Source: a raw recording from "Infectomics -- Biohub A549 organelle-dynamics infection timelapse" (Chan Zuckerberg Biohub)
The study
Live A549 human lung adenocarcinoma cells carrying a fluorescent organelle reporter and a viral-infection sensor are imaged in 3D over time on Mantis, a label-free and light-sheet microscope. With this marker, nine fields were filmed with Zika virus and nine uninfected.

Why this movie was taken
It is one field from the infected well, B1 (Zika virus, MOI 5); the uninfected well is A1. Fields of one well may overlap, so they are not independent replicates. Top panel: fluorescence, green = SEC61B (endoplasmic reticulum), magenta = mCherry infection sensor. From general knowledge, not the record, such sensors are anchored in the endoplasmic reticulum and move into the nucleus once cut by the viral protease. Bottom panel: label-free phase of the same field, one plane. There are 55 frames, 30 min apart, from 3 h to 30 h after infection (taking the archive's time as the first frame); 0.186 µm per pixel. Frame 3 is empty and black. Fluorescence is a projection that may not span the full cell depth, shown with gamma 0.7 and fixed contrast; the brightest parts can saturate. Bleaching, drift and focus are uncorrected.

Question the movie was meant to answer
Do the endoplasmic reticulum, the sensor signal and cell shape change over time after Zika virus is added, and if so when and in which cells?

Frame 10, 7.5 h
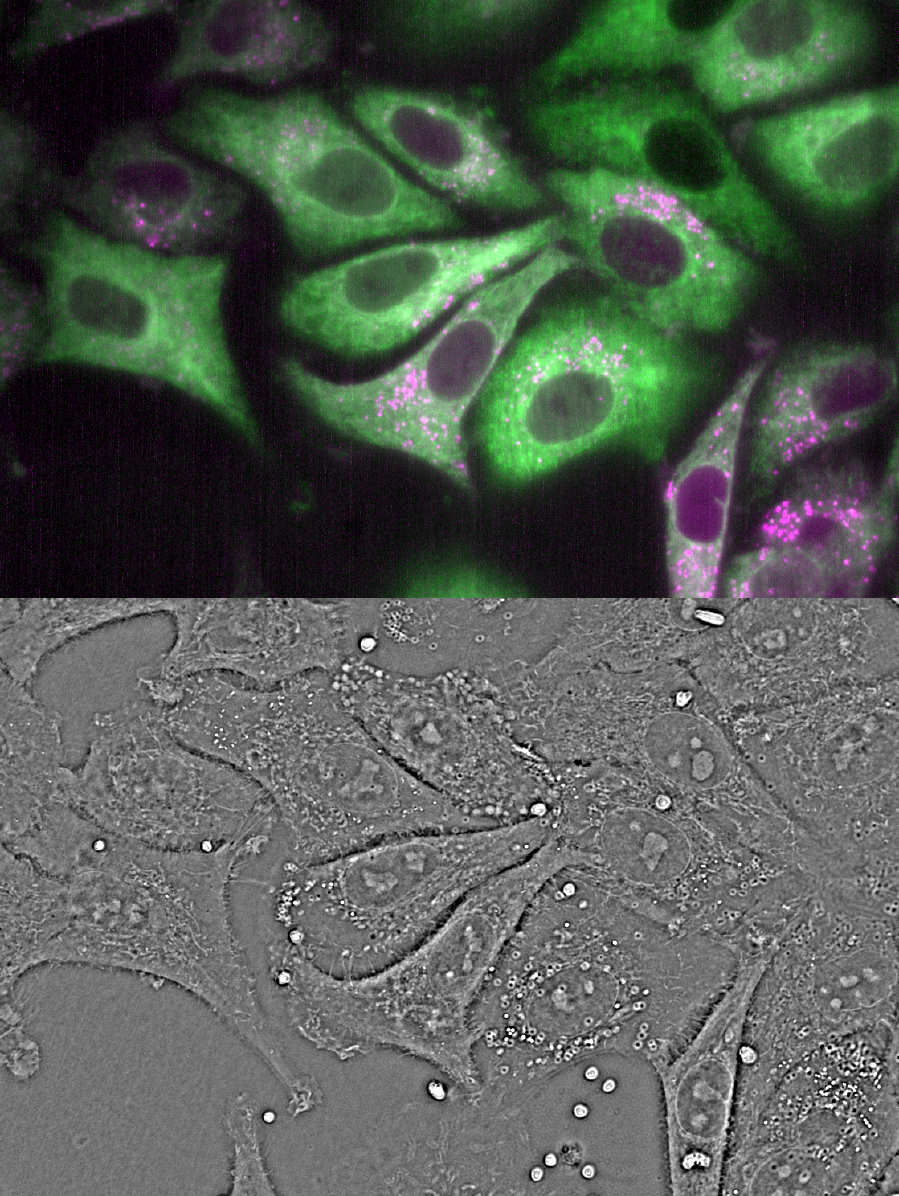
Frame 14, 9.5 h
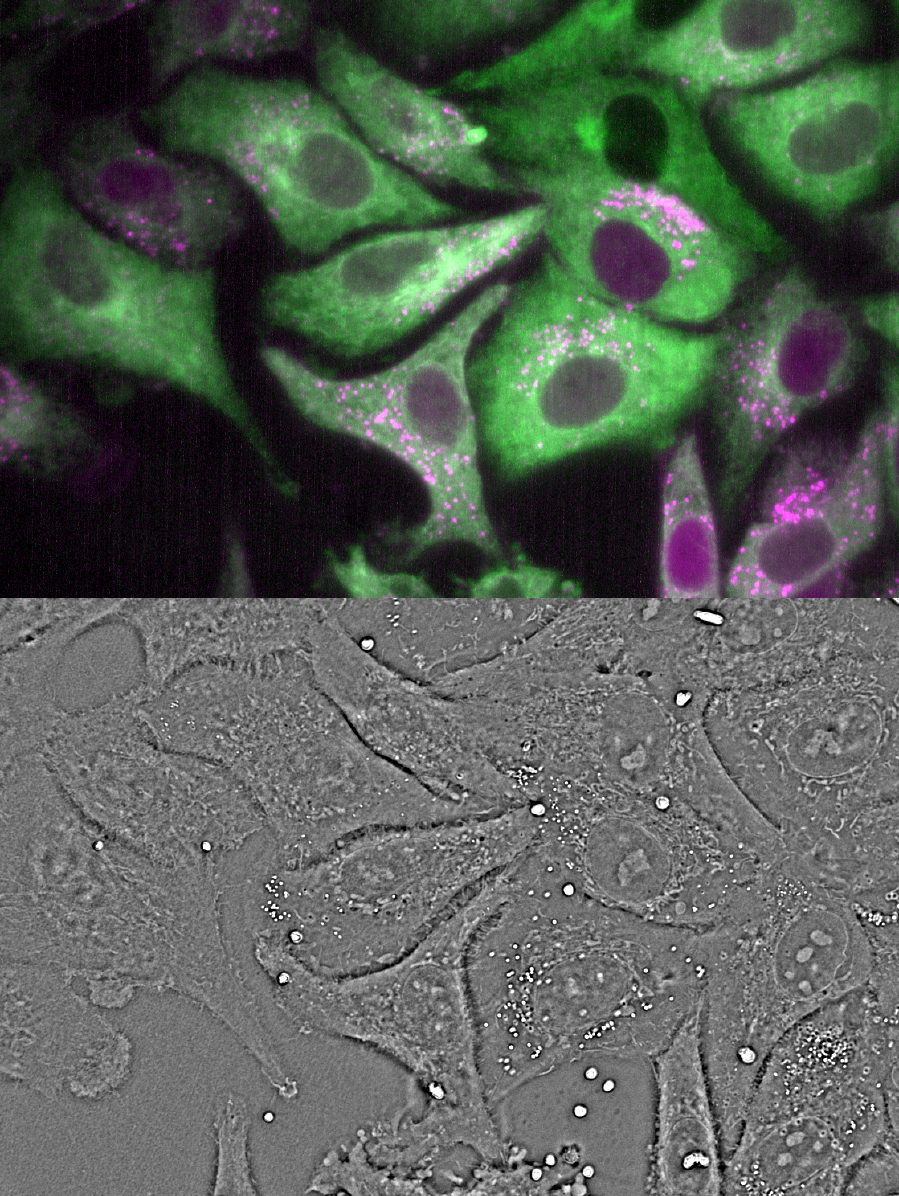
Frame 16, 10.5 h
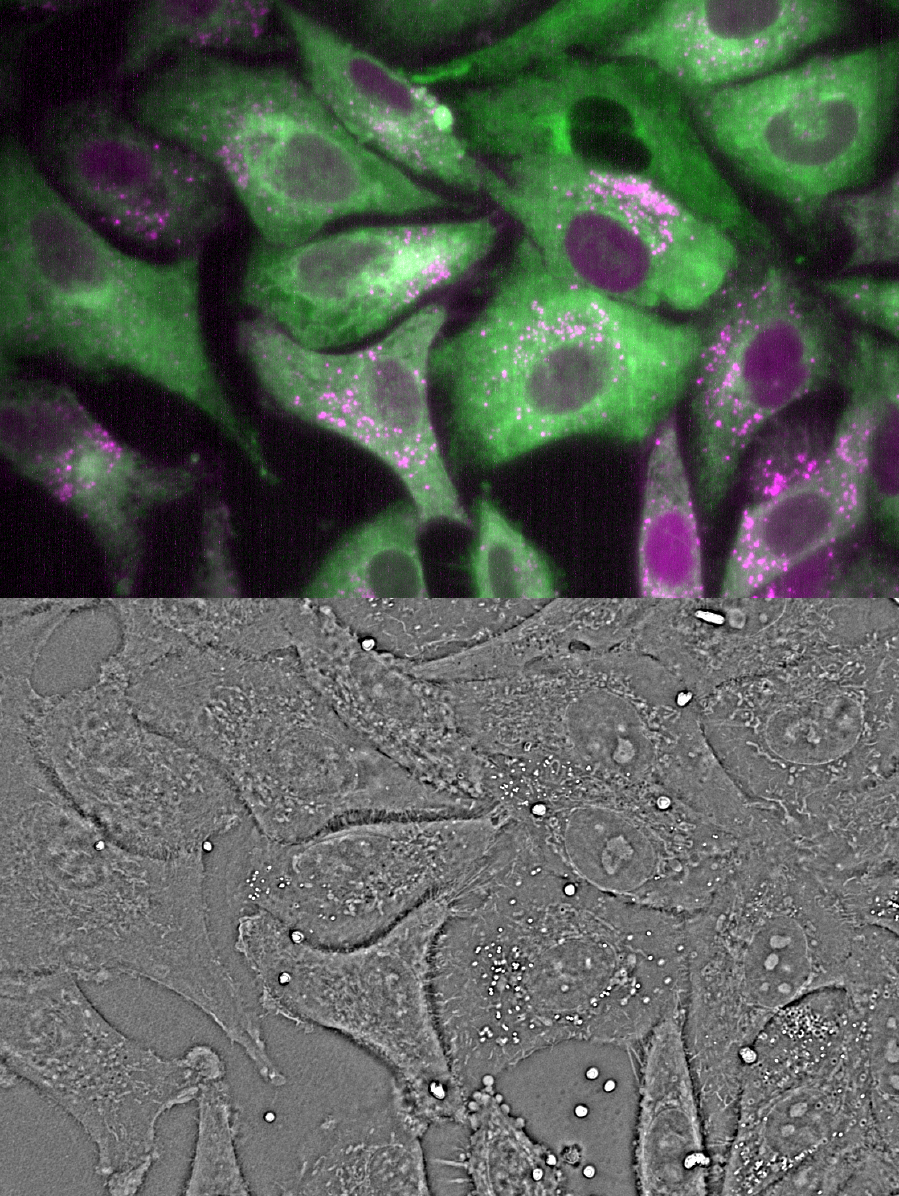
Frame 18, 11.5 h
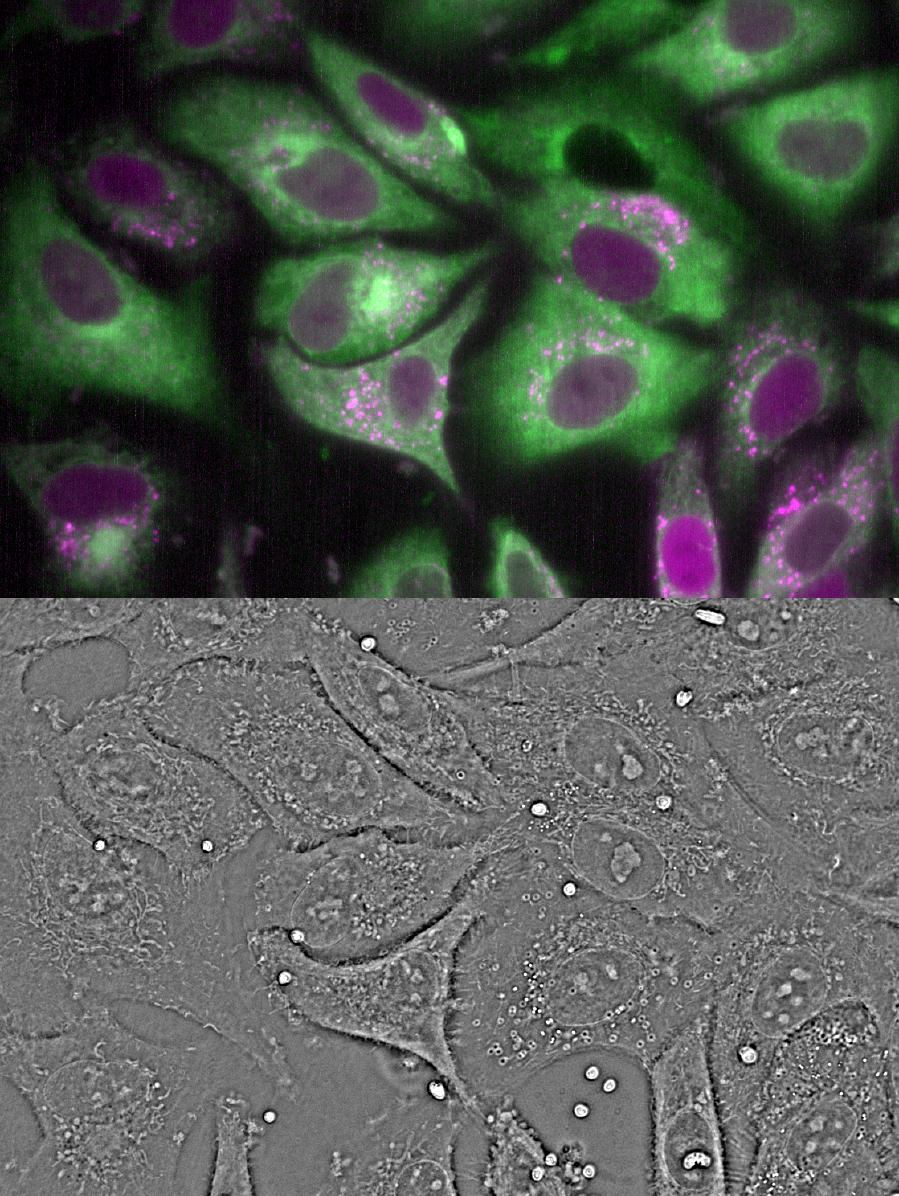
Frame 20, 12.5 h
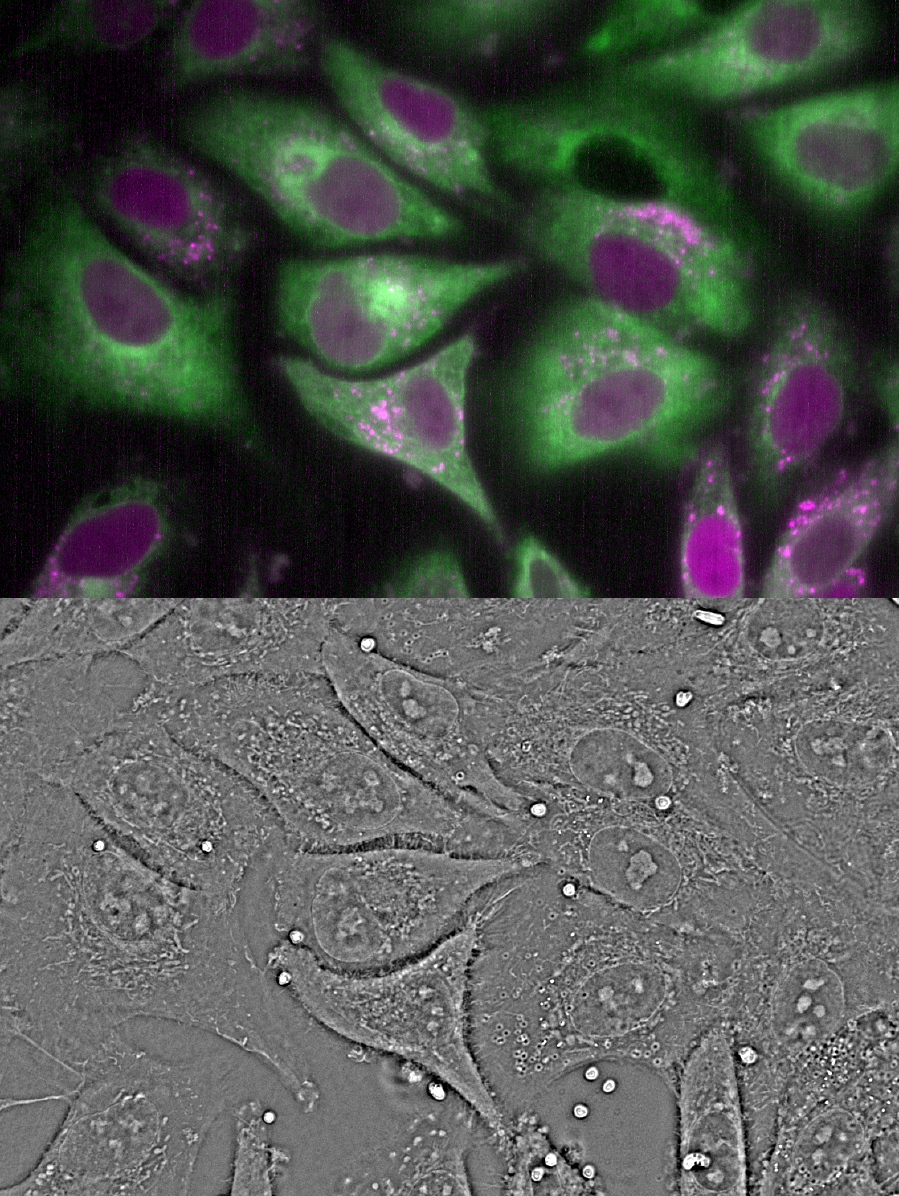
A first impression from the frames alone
Refractile granules disappear as the sensor is released. Seen: from 3 to about 8 h, phase shows a dense ring of refractile granules around the nucleus of the brightest SEC61B cell and similar groups in two other cells. In the brightest cell they scatter by about 9-10.5 h and are largely gone by about 13 h, while its nuclear mCherry rises. The leaf-shaped cell loses its blunt-end cluster on a similar schedule, and the lower right cell thins later. The notes describe the granules early but never follow their loss. Inference: if they are lipid droplets, they may be consumed by lipophagy or lipolysis as viral replication begins. Flaviviruses are known to change lipid droplet stores, in a direction that depends on cell type. A label-free change starting near sensor release would be a useful early marker. A shift of the single phase plane, or normal recovery from plating or feeding, could look the same.

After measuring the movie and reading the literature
Bright granules vanish with or without Zika virus
The bright granules in these lung cancer cells do become scarce in the first half of the movie, but they also do so in all three uninfected fields checked, and part of the apparent loss is a change of focus, so it is not by itself a sign of infection.

The granules are real and they go. In the brightest SEC61B cell a perinuclear ring of refractile bodies holds for hours, scatters and is nearly gone by 13-14 h. Bright and dark-centred granules near the nucleus fall from 108 at 3 h to 82 at 10.5 h and 25 at 13 h, while nuclear mCherry climbs from about 0.20 at 9.5 h to 0.28 at 13 h. The leaf-shaped and lower-right cells lose theirs over similar hours, by eye. The first reader's description holds.

The link to infection fails at the control. Bright granules fall in 3 of 3 uninfected fields by 64-78%, and in 3 of 3 infected fields by 75-84%, between 3-5.5 h and 12-14.5 h; half-times are 7.5-10.5 h and 7-7.5 h. One tracked uninfected cell falls from over 110 near-nucleus granules to 26 by 9 h, before the infected focal cell and without lasting nuclear mCherry, though some of its granules had moved outward rather than vanished. Loss therefore does not need the virus; its overlap with sensor release was measured in one cell and may be coincidence.

The display adds to the effect. Phase is one plane of a volume: granules flip between bright dots and dark rings from frame to frame, and mean green dips in 6 of 6 movies of both wells at 7-8 h and falls again from 11 h. A shared focus shift is the likely reason (inference), and it sharpens the apparent loss. It probably is not all, because the rings also vanish while the nuclear envelope stays sharp; without the z-stack this cannot be settled.

Some results lean the other way. Bright plus ringed counts end at 0.41-0.52 of the start in infected fields and 0.51-0.72 in uninfected ones, and the main movie alone stays low to the end. A small viral effect on top is possible, but there is one well per condition and starting content differs several-fold.

What the bodies are is untested. Shape and clustering suggest lipid droplets. Cultured cells are known to disperse and consume stored droplets once fatty acids are removed, which would fit handling before filming; the record does not say how cells were fed. Zika is reported to lower droplets in hepatoma cells and raise them in neural cells.

Verdict: observation confirmed, inference not supported. As an early infection marker it fails the refutation test that the first reader set.

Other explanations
Virus-driven lipolysis or lipophagy as the main cause, about 7%. For: nuclear mCherry rises from about 10 h as granules fall in the focal cell (1 of 1 cell measured); ZIKV lowers droplets in Huh7 cells. Against: 3 of 3 uninfected fields lose bright granules over the same hours.
Infection hastens or deepens an ordinary loss, about 15%. For: bright plus ringed counts at 12-14.5 h are 0.41-0.52 of the start in infected and 0.51-0.72 in uninfected fields; half-times are slightly earlier at threshold 65. Against: ranges touch, starting counts differ several-fold, one well each; at 9-11.5 h they overlap fully (0.39-0.60 and 0.54-0.67 share 0.54-0.60).
Pure focus artefact, about 12%. For: switching, dips in 6 of 6 movies. Against: rings also vanish with nuclei sharp. The missing z-stack is the decisive test.
Bodies are lysosomes or other dense organelles, about 25%; untestable here. Roundness, contrast and clustering favour lipid.
Light exposure affecting both wells, about 15%; not excluded, and also independent of virus.
These overlap and do not sum to one.

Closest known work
Nearest, opened (passages): PMC4446796. In Vero fibroblasts and other cultured cells, droplets cluster round the nucleus when loaded, then disperse and are consumed after fatty acids are removed, with no virus. Same: perinuclear cluster, scattering, loss. Differs: oleate loading, stained droplets, other cells. Left as new: only that unstained bodies do something similar in A549 cells, whose identity is unproven.
PMC7381349 (opened, passages): ZIKV reduces droplet number and volume, measured in Huh-7 at 24 h. Same direction, but there relative to uninfected cells.
PMC9667116 (opened, passages): ZIKV induces AMPK-ULK1 lipophagy in Huh7 and droplets shrink. The first reader's idea in another cell type; here uninfected cells also lose granules.
PMC9992922 and PMC10199480 (not opened; abstracts): more droplets in neural cells; autophagy hypothesised to raise droplet formation. Opposite direction.
PMC12621716 (abstract-length text only): cholesteryl-ester droplets increase early in flavivirus infection. Opposite direction.
PMC6922317 (opened, passages): label-free refractive-index imaging of lipid droplets in live cells; method precedent, no virus.

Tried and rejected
Puncta threshold 35 mostly counted cytoplasmic texture: falls were shallow and uninfected field 000001 showed none by 12-14.5 h. Thresholds 50, 65 and 80 all gave falls in 6 of 6 fields; 65 was used because its overlays matched visible granules.
Bright-only counting confuses focus with loss, so dark-centred rings were added. Ring counts carry a large background of other small holes; in uninfected fields 000001 and 001001 the sum rises again from 9-11.5 h to 12-14.5 h (242 to 303, 186 to 229), so whole-field sums are trends only.
Tracking of the uninfected nucleus slips after about 12 h (a check thumbnails); later nuclear values were discarded. The brief 0.25 at 5.5 h lies before the slip and is unexplained.
Depth of the darkest phase pixels did not serve as a focus measure: it showed no common step. Green also falls with bleaching and cell movement, so only the shared dip and partial recovery is used.
Late rises in puncta at 22-30 h occur in both wells and were not pursued.

